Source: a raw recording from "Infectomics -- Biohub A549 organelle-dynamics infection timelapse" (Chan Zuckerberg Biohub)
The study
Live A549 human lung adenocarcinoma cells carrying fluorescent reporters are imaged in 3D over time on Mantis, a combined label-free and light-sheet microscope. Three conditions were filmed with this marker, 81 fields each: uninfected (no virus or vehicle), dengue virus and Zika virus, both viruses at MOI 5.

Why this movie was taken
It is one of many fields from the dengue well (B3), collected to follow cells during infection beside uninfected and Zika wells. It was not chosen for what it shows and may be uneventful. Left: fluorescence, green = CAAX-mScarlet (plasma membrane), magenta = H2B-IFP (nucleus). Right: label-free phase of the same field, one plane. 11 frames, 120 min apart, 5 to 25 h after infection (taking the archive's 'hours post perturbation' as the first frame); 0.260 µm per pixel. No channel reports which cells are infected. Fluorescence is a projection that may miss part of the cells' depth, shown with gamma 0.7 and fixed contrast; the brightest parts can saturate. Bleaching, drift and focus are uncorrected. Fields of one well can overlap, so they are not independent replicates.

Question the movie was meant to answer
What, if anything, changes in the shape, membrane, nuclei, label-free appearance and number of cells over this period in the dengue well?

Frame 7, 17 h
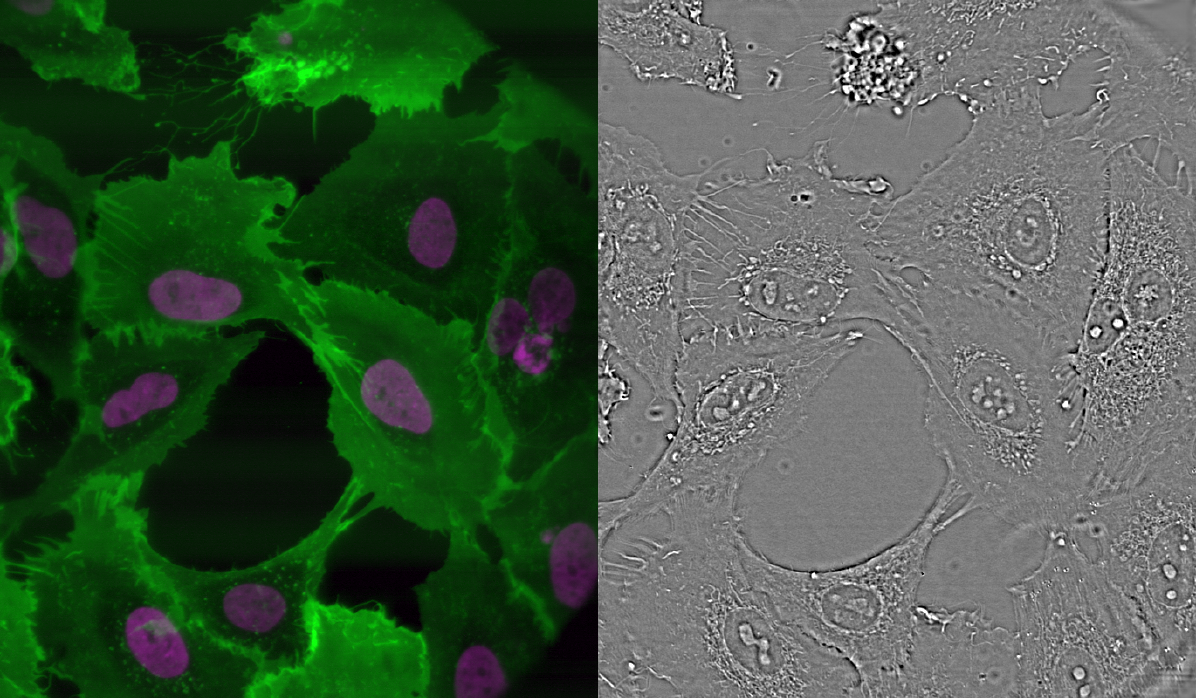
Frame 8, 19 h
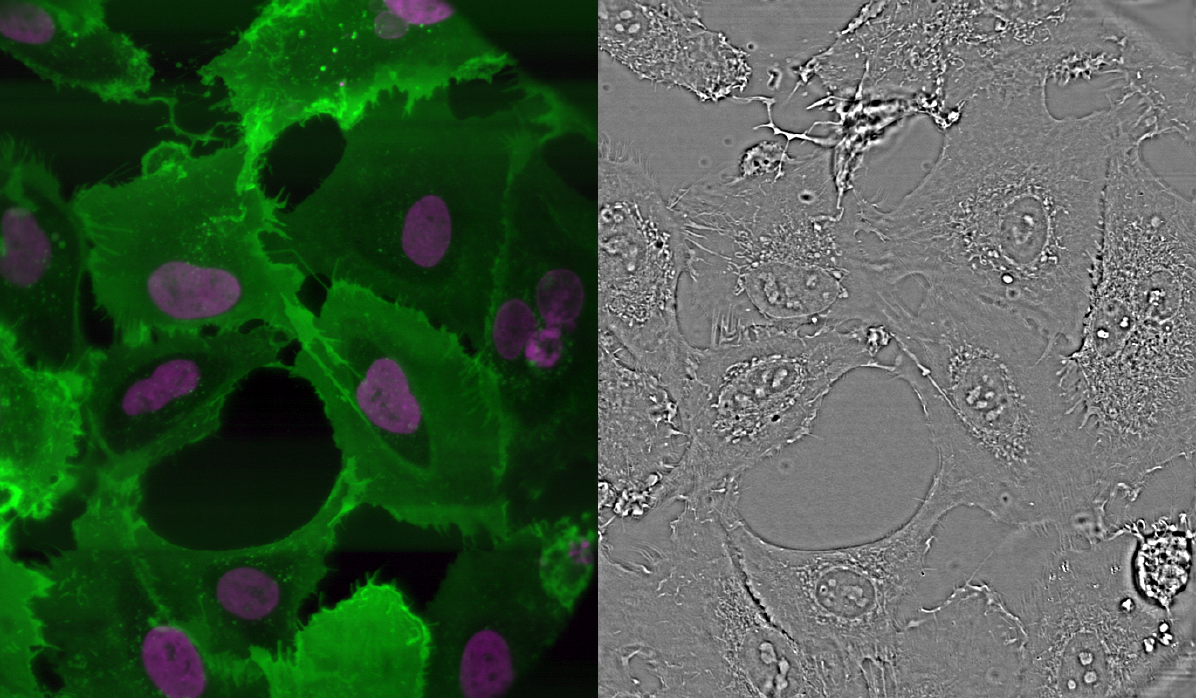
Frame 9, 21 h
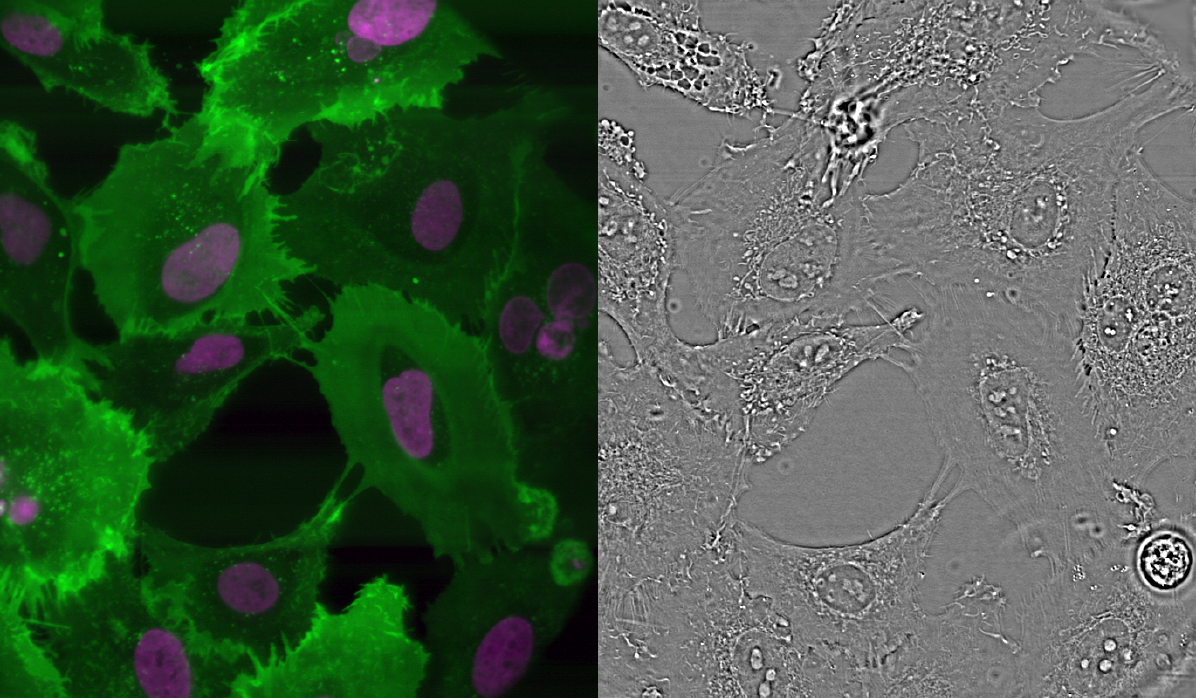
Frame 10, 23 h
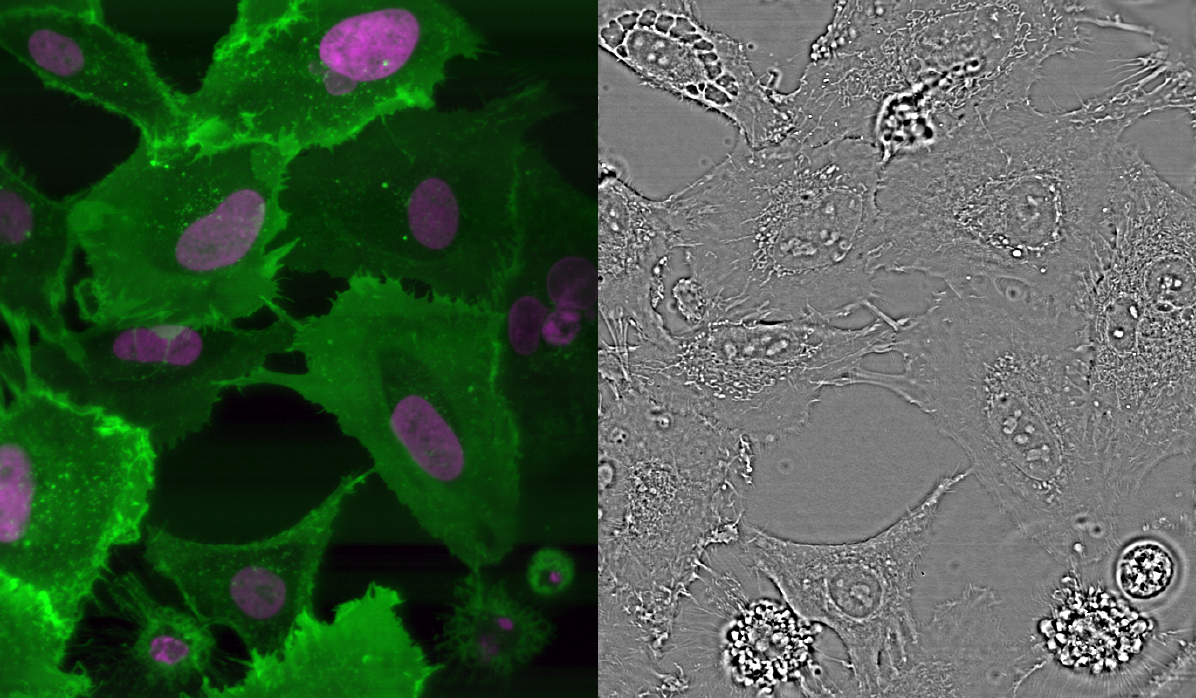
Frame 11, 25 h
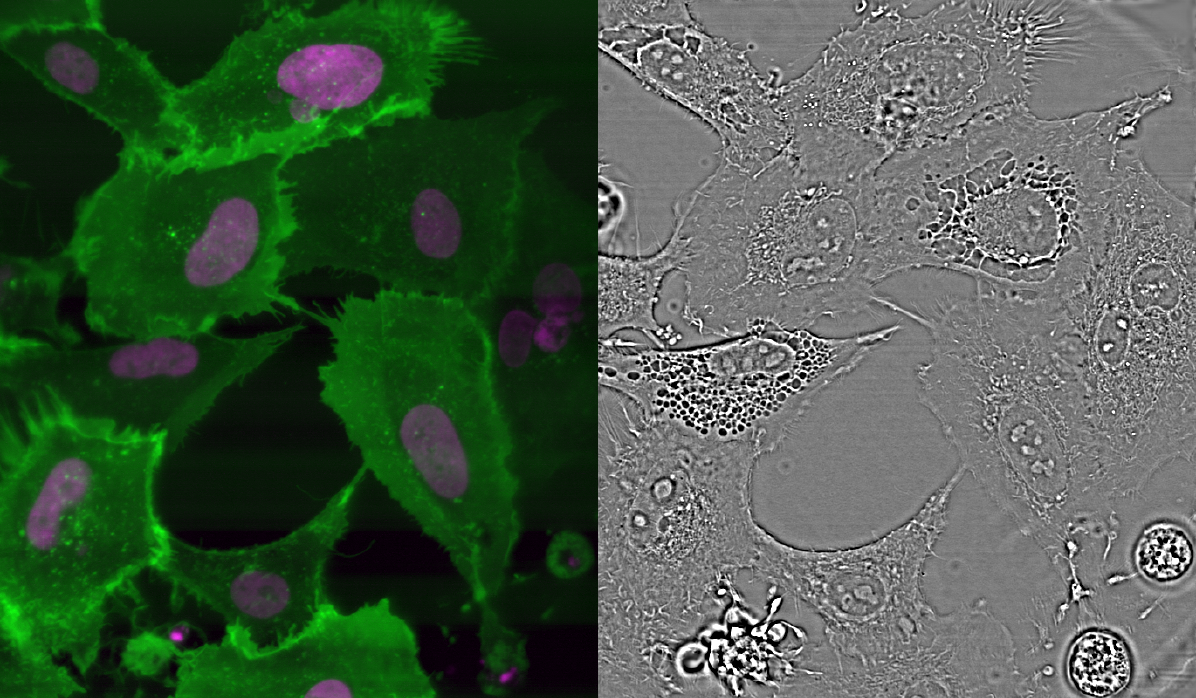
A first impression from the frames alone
Vacuoles coarsen and then largely clear without cell death. Seen: foam at 21 h becomes fewer, larger vacuoles by 23 h and is much reduced at 25 h, while the cell stays spread with its nucleus. Inference: vacuoles fuse and then shrink or empty, so this is a survivable, reversible state, unlike vacuolation that ends in lysis. If the vacuoles were endolysosomal, clearing could mean emptying to the outside; if ER, restored osmotic balance.

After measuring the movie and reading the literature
One cell's vacuoles enlarge, then partly disappear
In one cell of a dengue-exposed culture, bubble-like spaces appeared between 19 and 21 h, became fewer and larger by 23 h, and by 25 h had mostly gone from the front of the cell in the one plane shown, though large ones remained at the rear; the cell stayed spread and its nucleus looked normal.

What could not be tested comes first: no other z plane, no frame after 25 h, no infection or organelle marker. The claim rests on 1 of 1 foam cell that could be followed; three further foam cells in the dengue fields appear only in the last frame.

That one cell does change. At 19 h its cytoplasm is granular. At 21 h dark, bright-walled compartments crowd the front of the nucleus; at 23 h fewer, larger ones ring most of it; at 25 h the front is granular again except for a faint-walled remnant, while large elongated vacuoles persist behind. It is the same cell: nucleoli keep their arrangement and nuclear area stays near 125 µm2.

Outlined by hand, vacuoles number 21, 15, 12, with mean area 4.1, 11.2, 8.8 µm2 and total 86, 168, 106 µm2. Front area falls from 71 to 26 µm2 in the last interval, rear from 97 to 80. So vacuoles enlarge only up to 23 h, and then part of the area goes. Several measures limit this. Front texture drops from 40.7 to 31.8 but stays twice the 19 h value. Threshold totals rise at 25 h, although they mostly count granules. The foam detector misses this cell at 23 h, so it cannot confirm loss.

The display could contribute. The phase panel is one plane, so vacuoles that rose would seem lost, about one chance in four; sharp nucleoli, rear vacuoles and a fixed debris spot argue only against gross defocus. Phase contrast turns large vacuole interiors mid-grey, which biases automatic measures. The fluorescence is a projection and may hide CAAX on vacuole walls.

Foam was seen in two of four dengue fields and not in the single uninfected field, viewed by eye from 15 to 25 h. Zika cells showed irregular vacuoles, one in a contracting cell. One well per condition cannot make dengue the cause.

Seen, then: enlargement and partial regional loss in one plane, with the cell attached 4 h after foam was first seen. Untested: fusion, organelle, infection, route of emptying, reversibility and survival.

Dengue vacuolation is known and transient vacuolation is a recognised class. The nearest paper opened reports BK polyomavirus vacuoles fading by 48 h without gross damage. What is left as new is one dengue-exposed cell losing part of its vacuoles within 2 h, not found in these limited searches. The record reports nothing on it.

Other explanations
1) Vacuoles left the displayed plane as the cell reshaped, about 25%. For: one plane; faint-walled remnant; cell moved between 23 and 25 h. Against: nucleoli, one debris spot and rear vacuoles stay sharp. Substrate focus does not rule out a local rise of vacuoles.
2) Redistribution from front to rear without net loss, about 10%. For: the rear holds most of the area at 23 and 25 h, and the rear tip touches the field edge. Against: rear area does not grow, 97 to 80 µm2.
3) A different cell at 25 h, under 3%: same nucleoli and nuclear area.
4) An early step towards death instead of recovery. This concerns outcome and is compatible with the best explanation; it cannot be separated by 25 h. A Zika cell vacuolated at 23 h appears contracted and still vacuolated at 25 h. No honeycomb-foam cell was followed into death (0 of 4; 3 had no later frame).
5) Culture, light or well effect rather than dengue: one uninfected field and one well per condition cannot exclude it.

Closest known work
NEAREST OPENED: PMC11581322: BK polyomavirus causes transient vacuolation of kidney epithelial cells, obvious at 6 and 24 h, hardly visible at 48 h without gross cytopathic effect; vacuoles Rab7/LAMP1 positive, ER-marker negative. Same: virus-associated vacuoles that fade without gross damage. Differs: other virus and cells, very high dose, fading judged across the culture in the passages read, organelle identified. LEFT AS NEW: only a partial vacuole loss in one cell of a dengue well over 2 h.
PMC5342458 (opened): review separating transient from irreversible vacuolation; dengue and West Nile vacuoles presumed ER-derived. No single-cell dengue course in the passages read.
PMC7508361 (opened): Zika paraptosis-like vacuolation in muscle cells, citing Monel 2017 (PMC5470047, not available). Differs: linked to death.
PMC11496782 (opened): label-free phase imaging of Japanese encephalitis virus in Vero cells; perinuclear convoluted membranes, not foam.
PMC9640912 (opened; no match for vacuol, swell, collapse, cell death or A549): live ER reporter in dengue infection.
Abstract only: PMC7212415, fish nodavirus vacuoles fuse and enlarge with rising death; PMC8121593, dengue exposure vacuolates monocytic phagocytes; PMC11274238, reversible serum-induced vacuolation in fish cells.

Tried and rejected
Threshold blobs: 30, 52, 60, 42, 71 objects and 25, 59, 80, 79, 98 µm2 at 17, 19, 21, 23, 25 h. They outlined granular texture, counted 52 objects at 19 h when no vacuoles are visible, and rise at 25 h, against clearing. Rejected as a vacuole measure but reported.
Seeded watershed: basins leaked (hundreds of µm2; totals 1583, 1598, 1601); only its nucleus and debris readings are used.
Honeycomb detector: main 8 at 15 h (no foam visible there, a false call), 5 at 21 h, 0 at 23 h (misses the obvious foam), 34 at 25 h (located in the whole field; 0 in this cell); 004005 15 at 25 h; uninfected, Zika and two dengue fields 0. Because it misses large vacuoles, its zeros are weak and it says nothing about clearing.
CAAX outlines of vacuoles were sought by eye and not seen.

